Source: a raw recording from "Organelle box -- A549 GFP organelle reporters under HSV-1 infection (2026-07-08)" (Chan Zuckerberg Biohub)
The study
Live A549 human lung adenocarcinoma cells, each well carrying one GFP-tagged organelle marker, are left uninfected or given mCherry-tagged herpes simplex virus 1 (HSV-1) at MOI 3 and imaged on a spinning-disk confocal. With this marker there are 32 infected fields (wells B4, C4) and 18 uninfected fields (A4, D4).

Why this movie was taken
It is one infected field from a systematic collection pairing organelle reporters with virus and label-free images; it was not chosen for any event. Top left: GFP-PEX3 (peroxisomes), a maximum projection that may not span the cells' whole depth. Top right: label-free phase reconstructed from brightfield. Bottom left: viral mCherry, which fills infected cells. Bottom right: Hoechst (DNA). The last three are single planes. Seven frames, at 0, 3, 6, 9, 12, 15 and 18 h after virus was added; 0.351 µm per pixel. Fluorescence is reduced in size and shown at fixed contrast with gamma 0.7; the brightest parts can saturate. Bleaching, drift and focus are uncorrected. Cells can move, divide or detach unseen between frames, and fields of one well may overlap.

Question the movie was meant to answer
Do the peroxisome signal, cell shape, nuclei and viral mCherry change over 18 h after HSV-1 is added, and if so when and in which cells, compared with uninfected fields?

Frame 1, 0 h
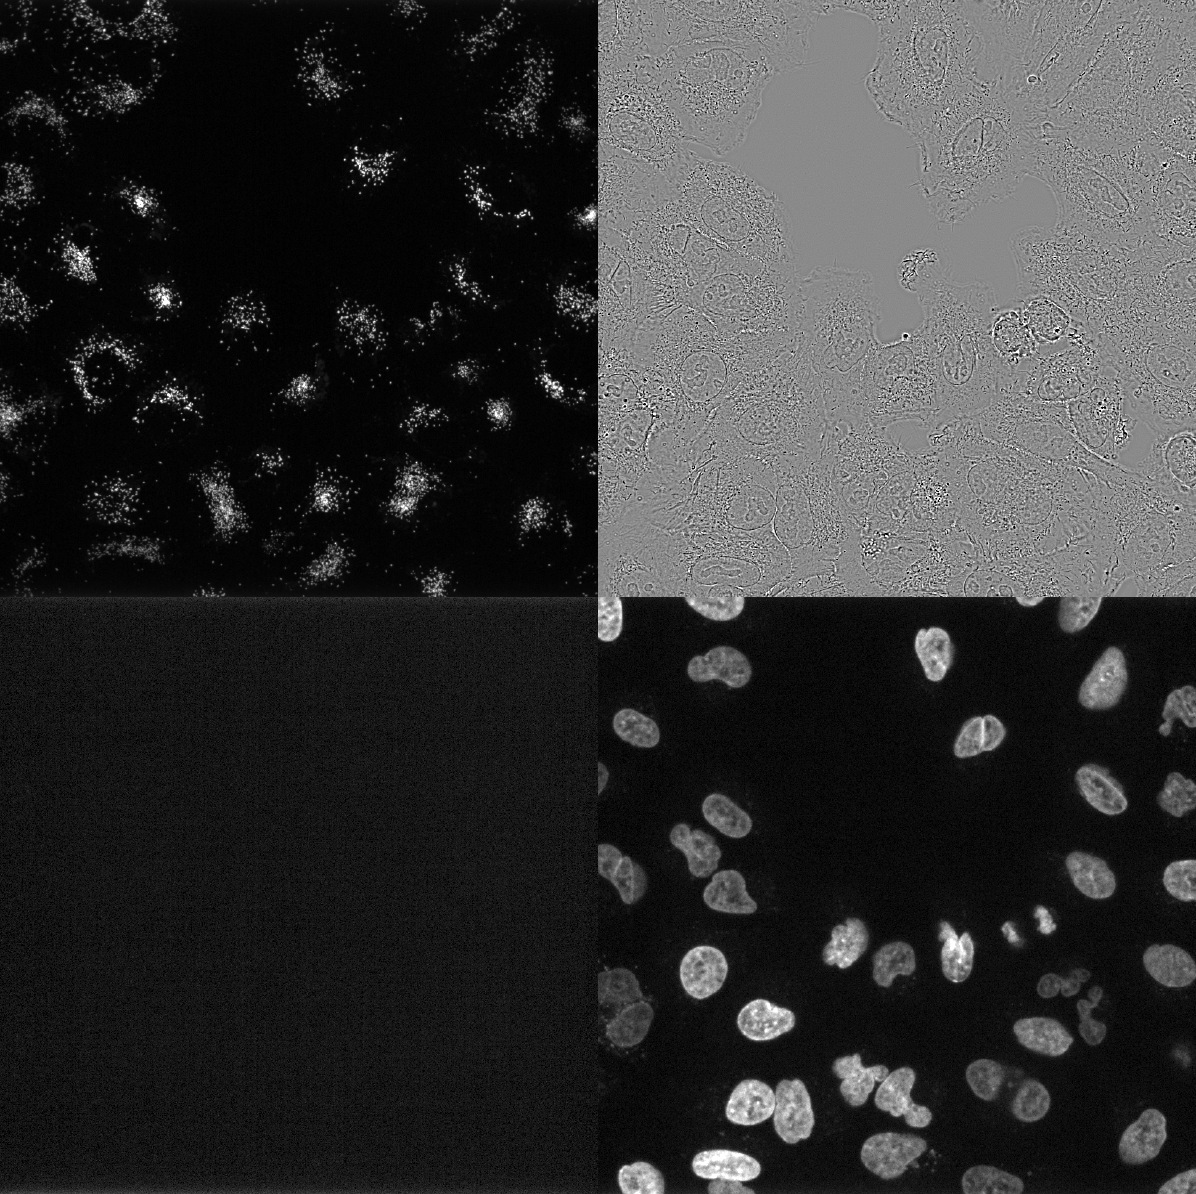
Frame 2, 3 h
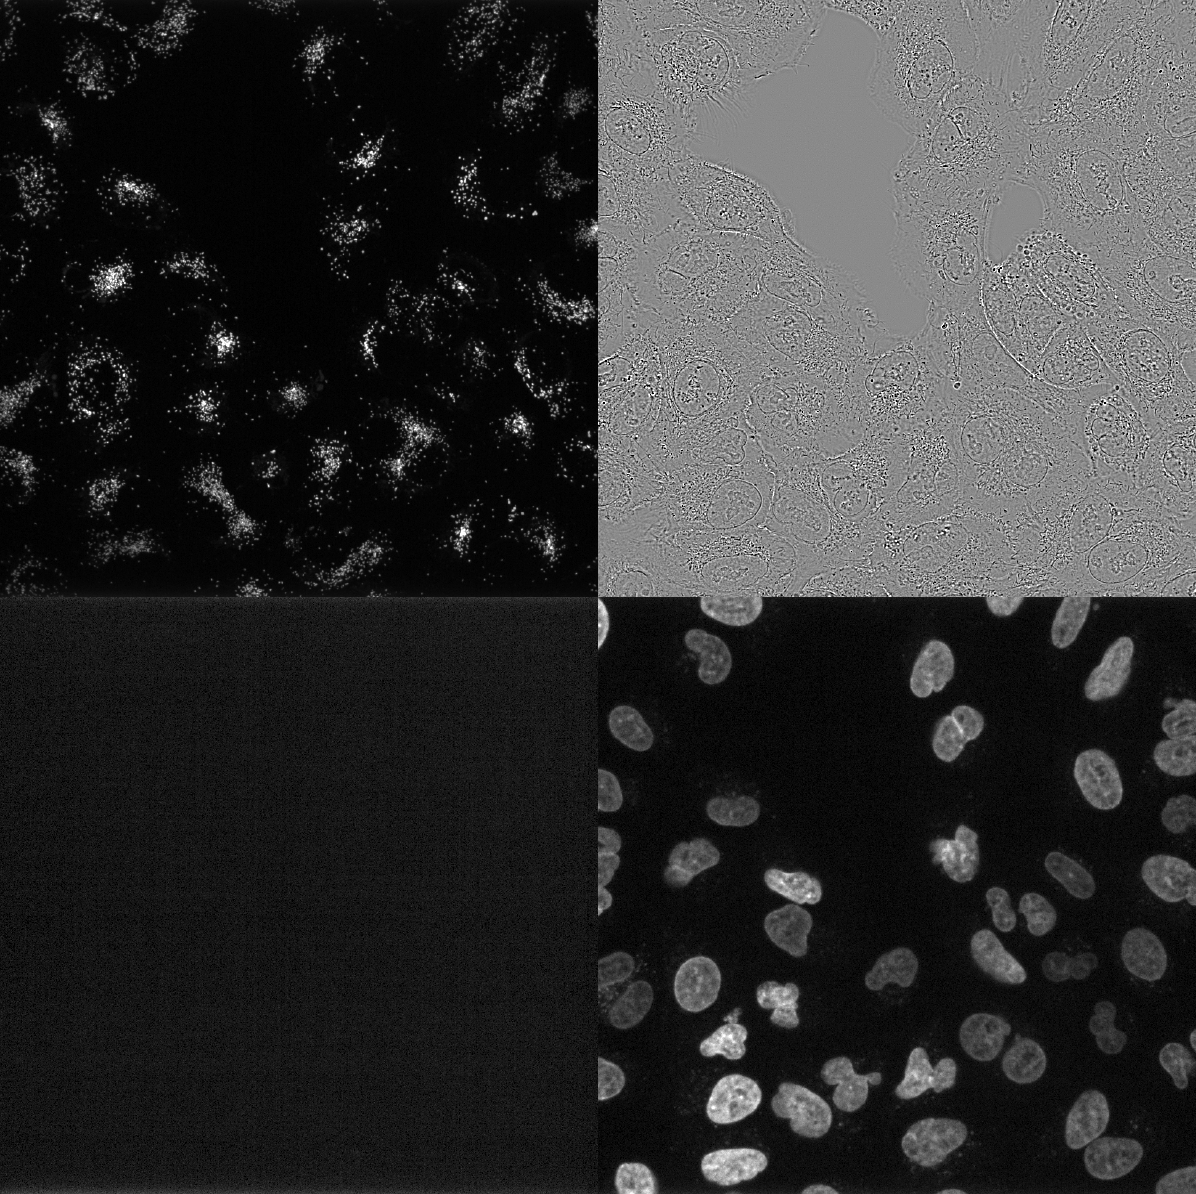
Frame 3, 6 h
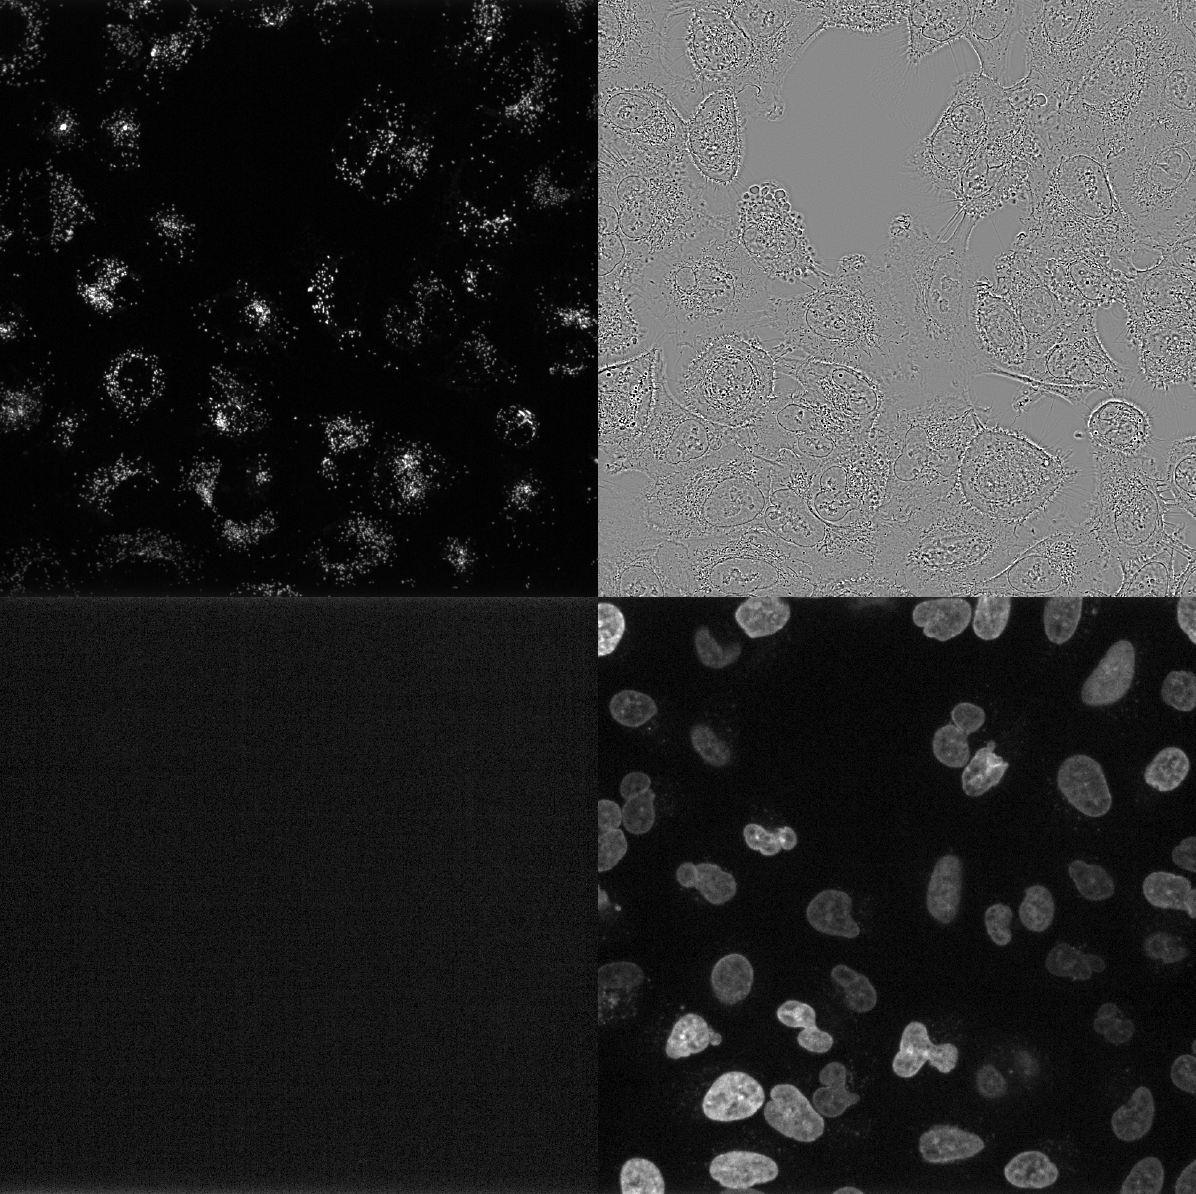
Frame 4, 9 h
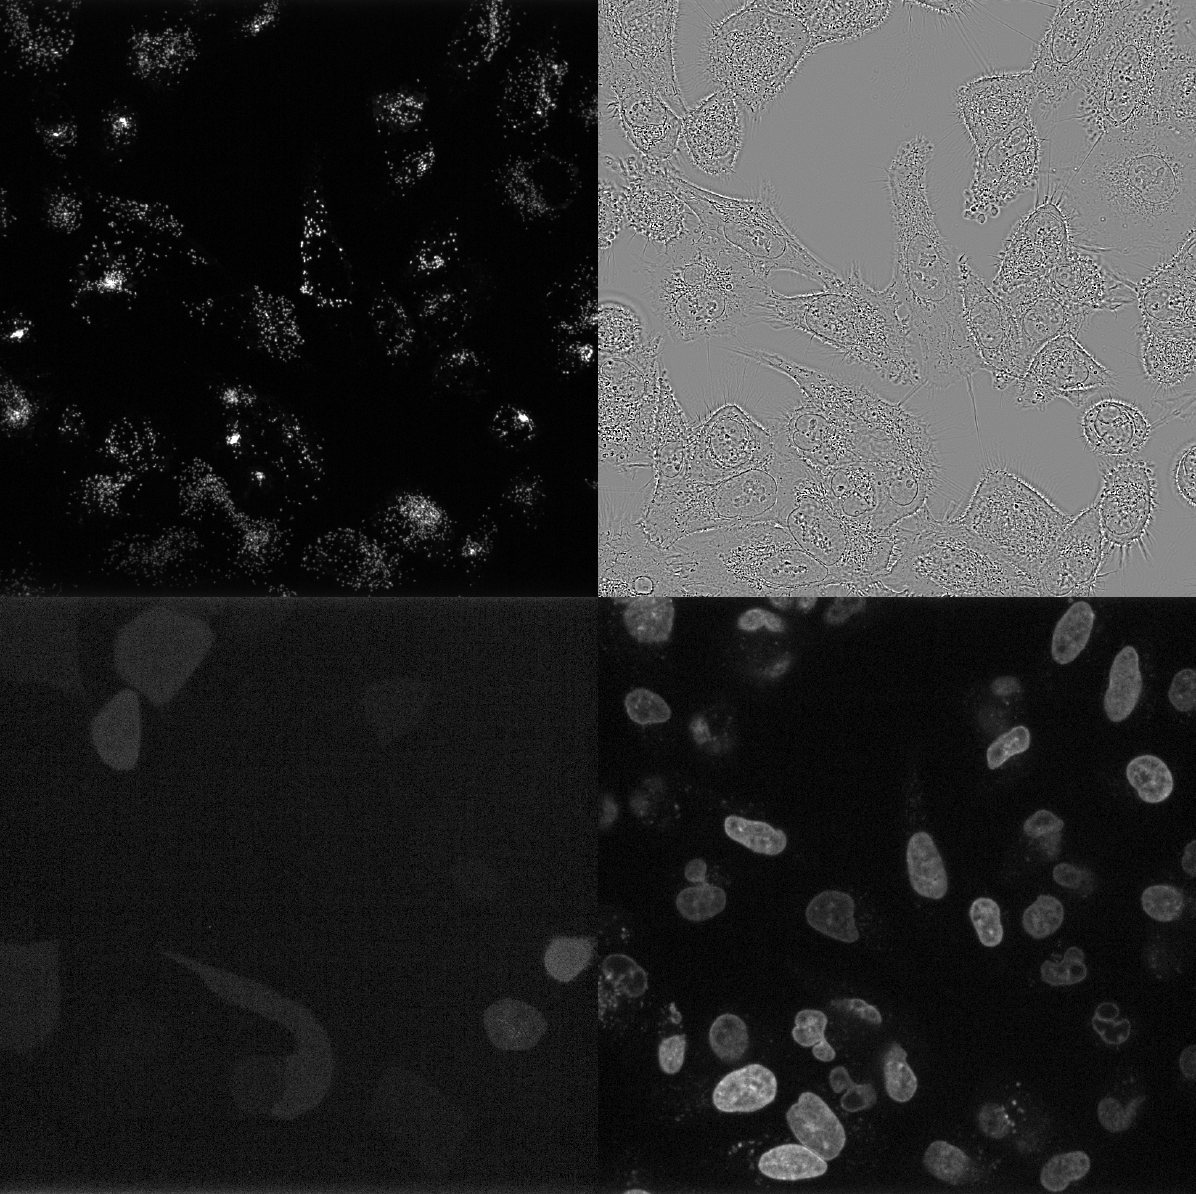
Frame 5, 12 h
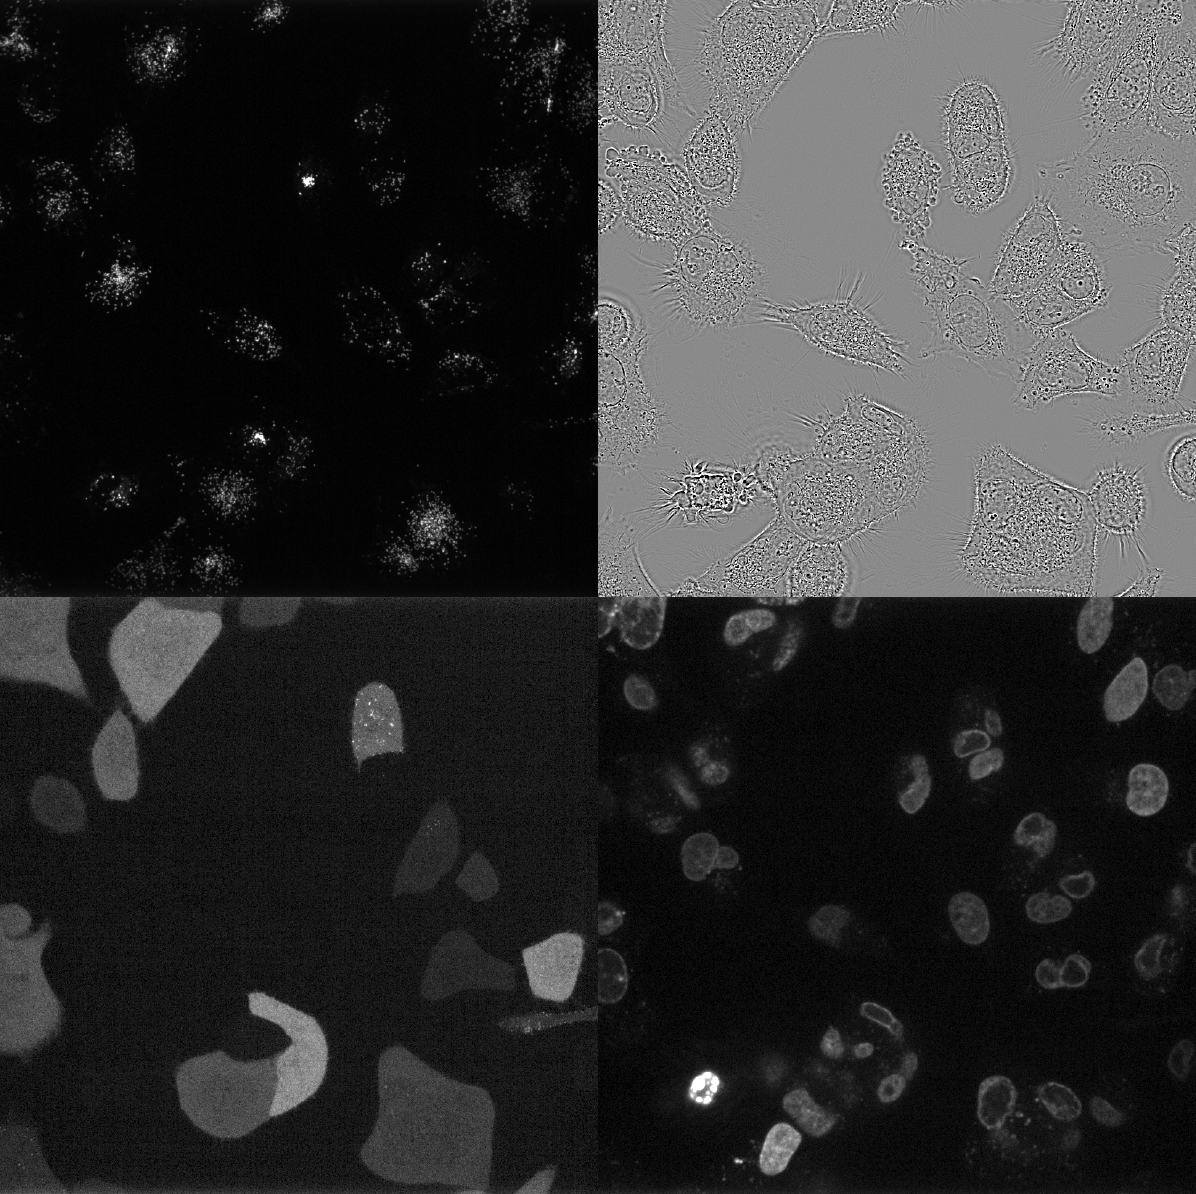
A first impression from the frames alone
PEX3 signal is mostly lost before viral reporter becomes strong, then plateaus. Seen: PEX3 puncta become fewer and dimmer between 0 and 12 h, when mCherry is absent or still modest, and change little from 12 to 18 h while mCherry climbs steeply. The notes put the fall at more than half, with no comparable loss in uninfected fields. Known: HSV-1 has been reported to raise peroxisome biogenesis, and virion host shutoff acts early on mRNA. Inference: an early, self-limiting effect such as mRNA decay or shutoff of reporter synthesis, or actual peroxisome loss, would fit this timing better than a late cytopathic effect. A limited projection depth in thickened cells remains a serious alternative.

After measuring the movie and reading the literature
Peroxisome reporter fades before viral reporter gets bright
In four of four herpes-infected fields, but neither of two uninfected ones, the glow of a peroxisome tag fell by about half by 12 hours, before the virus's red marker became bright, partly in cells that kept their outline; the cause was not tested.

First, what is missing. The clip has no GFP-only, vhs-null or UV-inactivated comparison, no endogenous peroxisome stain and no full-depth sum, so cause is untested. The maximum projection could have produced part of this result: as cells round, peroxisomes stack or leave the projected depth. Averaging alone did not, because linked cells show it.

The observation stands. Field GFP-PEX3 falls in 4 of 4 infected fields from two wells, to .39-.52 at 12 h and .37-.44 at 18 h, and in 0 of 2 uninfected fields. By 12 h 81-98% of the 18 h loss is made while mCherry is at 27-34% of its final level. "Before" means before mCherry is strong: in the main field the largest step, 9-12 h, coincides with its first rise, and mCherry has its own delay. Ring-like Hoechst is already seen in some nuclei at 9 h.

The test the claim most needed was whether cells that keep their outline also fade. They do: at 9-12 h 35 of 42 footprint-stable linked infected cells fell (fold 0.76), against 26 of 40 control cells (0.97). Earlier steps are small (0.90, 0.89). Cells that shrank fell far more (0.42, 33 of 34), so shape accounts for a real share. A stable outline does not prove a stable height. Footprint-matched infected cells lie below the control median in 38 of 43 cases at 12 h, but at 9 h the deficit is marginal (p 0.058).

The plateau is better called a pause. Footprint-stable cells hold at 1.00 over 12-15 h (36 of 71 fell), then lose again, 0.91, over 15-18 h (62 of 86). Continued decay after a simple stop in synthesis predicts a steeper fall, so neither shutoff nor retraction alone explains the pause.

mCherry does not predict dimming: footprint-matched positive and negative cells are equal at 12 h (83k, 80k), and late in one field brighter mCherry goes with more GFP. A bystander effect is not excluded. True peroxisome loss is less likely, since matched puncta counts reach 77-82% of control at 18 h, but overlap makes counts soft. Single-spot dimming also occurs in controls (.70-.76 against .55-.72).

Host shutoff is plausible from print: about 30% of cellular mRNA degraded per hour. The nearest opened peroxisome paper, PMC9366835, says HSV-1 raises peroxisome number, the opposite direction, though a reporter need not follow number. What is new is only this reporter's time course. The record has no paper. Summing the archived stacks and staining endogenous PEX3, PEX14 and PMP70 would decide it.

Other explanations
1) Thickening, stacking or leaving the projected depth as the main cause (about 25%). For: cover falls and levels with GFP; shrunk cells lose most. Against: loss in footprint-stable linked cells. Not excluded: a cell can thicken with unchanged outline, and no height was measured. Hoechst sharpness gave no consistent relation (rho -0.58 in B4_7 at 6 h, +0.32 in B4_9 at 18 h).
2) True peroxisome loss, including pexophagy (about 10%). For: puncta .56-.77 at 12 h; footprint-matched 32 against 62. Against: 40 against 52 at 18 h, and 55 against 67 in the widest cells. Dim or overlapping puncta lower the count, so number is not truly measured.
3) Bleaching, lamp drift or growth alone (<3%): the controls do not fall at field level, but D4 per-nucleus GFP does (145k to 104k) as nuclei rise from 41 to 72.
4) Cell loss alone (<3%): main nuclei 47 at 0 h, 48 at 18 h, though fragments may inflate late counts; linked cells dim.
5) Paracrine or general stress effect on cells not expressing virus: not separable. mCherry-negative cells are as dim; most cells become positive by 18 h, and single-plane mCherry can miss raised cells.

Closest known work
Nearest opened: PMC9366835 (passages) states that peroxisome numbers increase during HSV-1 infection, citing the authors' earlier work, which my searches did not find and I did not read. Same virus and organelle; opposite direction, and organelle number rather than a PEX3-GFP reporter.
PMC7925104 (opened, passages): vhs degrades about 30% of cellular mRNAs per hour to 8 h, host transcription drops to 10-20%, fibroblasts. Possible mechanism; no peroxisome imaging in the passages read.
PMC7539533 (opened, passages): HSV-1 proteome to 18 h, HaCaT, MOI 10; 496 human proteins down more than twofold, biggest changes late. No peroxin passage found; tables unavailable.
PMC5320731 (opened, passages): VP16 dampens peroxisomal MAVS signalling; no abundance seen in passages read.
Abstract openings only: PMC7064786 (HIV Vpu) and PMC11359511 (influenza M2) reduce the peroxisome pool; PMC6070287 reports early translational shutoff then recovery in HSV spread.
Left as new: the time course of this live reporter in A549 cells, including loss in footprint-stable cells and the 12-15 h pause.

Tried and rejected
Watershed of mCherry-positive cells failed (merged cells); replaced by footprint area. A check cell-area texture measure replaced by cover. My first draft said decline precedes cover loss in three of four fields: that is too strong, as cover slips from 3 to 6 h in all four (.88-.87, .97-.93, .90-.84, .86-.84), so it was dropped. Low mCherry calls also occur in uninfected cells (A4 3 h, D4 18 h), so weak positives are unreliable. A GFP-mCherry anticorrelation was sought and not found; B4_9 late is positive (rho 0.60 at 18 h). GFP per covered area fell to .46-.62 against .91-.96, but is ambiguous in a maximum projection. Last literature search refused.

